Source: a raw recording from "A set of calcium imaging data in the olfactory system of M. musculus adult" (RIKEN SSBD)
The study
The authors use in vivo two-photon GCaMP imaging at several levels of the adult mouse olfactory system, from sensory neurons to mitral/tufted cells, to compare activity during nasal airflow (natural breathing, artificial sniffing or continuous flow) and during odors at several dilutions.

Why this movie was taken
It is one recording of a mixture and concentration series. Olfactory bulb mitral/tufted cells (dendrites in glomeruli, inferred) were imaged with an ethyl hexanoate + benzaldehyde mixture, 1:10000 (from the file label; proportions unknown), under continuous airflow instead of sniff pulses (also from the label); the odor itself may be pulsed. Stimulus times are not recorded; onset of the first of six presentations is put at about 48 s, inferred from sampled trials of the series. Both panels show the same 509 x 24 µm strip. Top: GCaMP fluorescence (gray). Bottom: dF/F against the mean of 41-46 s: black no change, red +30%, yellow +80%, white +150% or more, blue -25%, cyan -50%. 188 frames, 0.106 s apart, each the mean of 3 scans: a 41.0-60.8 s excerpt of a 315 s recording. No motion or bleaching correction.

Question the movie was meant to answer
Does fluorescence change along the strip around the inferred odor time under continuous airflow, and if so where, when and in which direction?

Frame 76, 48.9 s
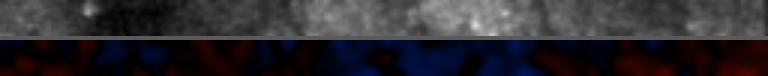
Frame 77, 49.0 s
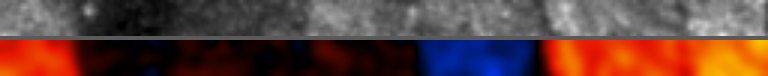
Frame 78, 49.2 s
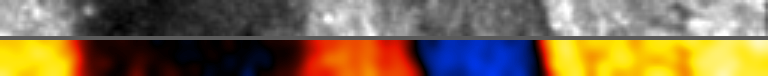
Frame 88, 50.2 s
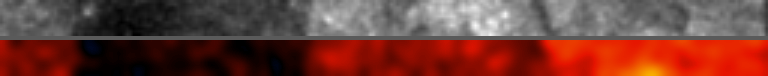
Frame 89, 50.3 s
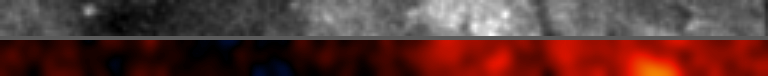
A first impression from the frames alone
Two odor waves about 0.6 s apart although airflow is continuous. Seen: excitation peaks near 49.3 s, falls at 49.6-49.7 s and peaks again near 49.9 s in the excited domains, while the brightest domain shows the same rhythm inverted. Before the odor no such shared rhythm is visible. Established: sniffing normally patterns this input, and continuous flow should remove that pattern. Inference: odor may arrive unevenly or in pulses, residual respiration or blood-flow-linked drive may be revealed only when odor is present, or a glomerular excitation-inhibition cycle may be reset by odor onset. The match to the 0.6 s artificial-sniff period in the companion recordings makes a delivery cause worth excluding first. The different trough depths (end and moderately bright domains fall to about +15-25%, tissue beyond the seam only to about +50%) mean the rhythm is filtered differently by each glomerulus.

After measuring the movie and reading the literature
Two response waves probably mirror two odor pulses
In two recordings under steady airflow, mouse smell-processing tissue responded to odor in two waves 0.6 seconds apart, probably because the odor arrived as two short puffs, although the odor delivery itself was not recorded.

Not tested: no odor detector, valve, pressure or breathing trace exists here, and only the first of six presentations is included. The waves are seen; their cause is inferred.

The observation is confirmed. Under continuous airflow all four excited regions of the strip rise at about 49.0 s, peak near 49.3 s, fall, and peak again near 49.9 s. The brightest region does the reverse: it falls about 26%, returns to baseline, falls again, and then rises to about +21%. Intervals are 0.58-0.63 s, and the trough is beyond resampled noise in 4 of 4 excited regions. The dark region stays flat and neighbours change in opposite directions, so illumination, three-scan averaging or excerpting would not produce it.

The doublet repeats in the one other continuous-flow movie, with the other mixture, at 0.59-0.64 s. Both periodic-flow movies also show two waves in the excited regions, at 0.53-0.60 s. All four movies show the same strip, so the sample is two continuous events in one preparation. Outside the odor, the main movie shows no detectable 1.67 Hz rhythm in any region, while the same test finds it in every region of both periodic movies. The sniff-like interval is therefore seen only with odor.

The brightest region hints at the cause. Periodic airflow drives it without odor, and odor suppresses it. Between waves it stays at -36 to -42% in 2 of 2 periodic events and recovers to baseline in 2 of 2 continuous events. This fits airflow staying on while odor is briefly off. The excited regions fall at similar rates after either wave in 7 of 8 comparisons at 0.2 s. I infer, at about 82%, that two odor pulses were delivered. The record itself allows for this.

Some measurements go the other way. Continuous intervals are slightly longer than periodic ones. The first fall is nominally shallower in 8 of 8 comparisons, which could mean incomplete odor shut-off as well as arrival of the next pulse. Lingering odor could also explain the brightest region's floor in periodic gaps. A flow disturbance tied to the odor valve (about 10%) and an intrinsic cycle (about 5%) remain open.

The first reader was right to put delivery first. The claim that each glomerulus filters the rhythm in its own way is only partly supported: two regions keep similar trough depth, but the moderately bright one varies from 0.19 to 0.68 of the smaller peak.

Following of odor pulses in constant flow, with both excited and suppressed mitral/tufted cells, is already published (PMC9145232). Little is left as new. The practical lesson is that 'continuous' in these labels may describe the airflow only.

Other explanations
Airflow disturbance locked to the odor valve, or residual airflow pulsing (about 10%). For: interval near the sniff period. Against: no 1.667 Hz signal outside odor in the main movie (12 of 12 region-periods), and D recovers in the gap in 2 of 2 events. These do not exclude a flow change present only during odor delivery.
Intrinsic excitation-inhibition cycle reset by odor onset (about 5%). For: D is inverted and rises after the odor (+21%, +18%). Against: nearly the same interval in 4 excited regions and both mixtures, near the sniff clock, with no damped third cycle. Not tested by sensory-input imaging.
Respiration or blood flow gating the odor (about 2%). Against: similar timing in 2 of 2 events and no rhythm outside odor. Respiration was not recorded.
Imaging or processing artefact (<1%). Against: opposite signs in neighbours, flat dark region.
First reader's glomerulus-specific filtering: only partly supported. Trough/smaller-peak ratios are similar in four events for A (0.20-0.33) and F (0.56-0.62); C varies with mixture and flow, 0.19 and 0.44 (continuous), 0.60 and 0.68 (periodic). Indicator decay is not separated from circuit filtering.

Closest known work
Nearest: PMC9145232 (opened, passages read). Mouse mitral/tufted cells follow odor pulses at 2 Hz and up to 20 Hz with air flow held constant by blank valves; some cells depolarise, others hyperpolarise. Same: pulse-following of both signs. Differs: electrophysiology, freely breathing animals, documented pulses. Left as new here: only a glomerular-imaging example with artificial flow, in one preparation, with undocumented pulses.
PMC3027679 (opened, passages read): rats with controlled nasal flow; continuous clean flow gave no slow bulb rhythm. Differs: rat, field potentials, no odor in that test.
PMC6597857 (opened, passages read): artificial inhalation with GCaMP; inhalation-linked suppression in some mitral/tufted cells. Differs: inhalation, not odor, is pulsed.
PMC8127944 (opened, passages read): glomerular signals during natural plumes; irregular input, breathing mice.

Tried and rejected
Pre-odor rhythm by lock-in, spectra and correlation: not found in the main movie, found in periodic movies by the same test. Illumination, duplication, saturation: rejected. Trough depth as a fixed glomerular fingerprint: fails for C. D overshoot between waves: withdrawn, within pre-odor range. D decay comparison: uninformative, too noisy. Testing six presentations: impossible from the excerpts. Spline peaks for D in periodic movies: not meaningful.

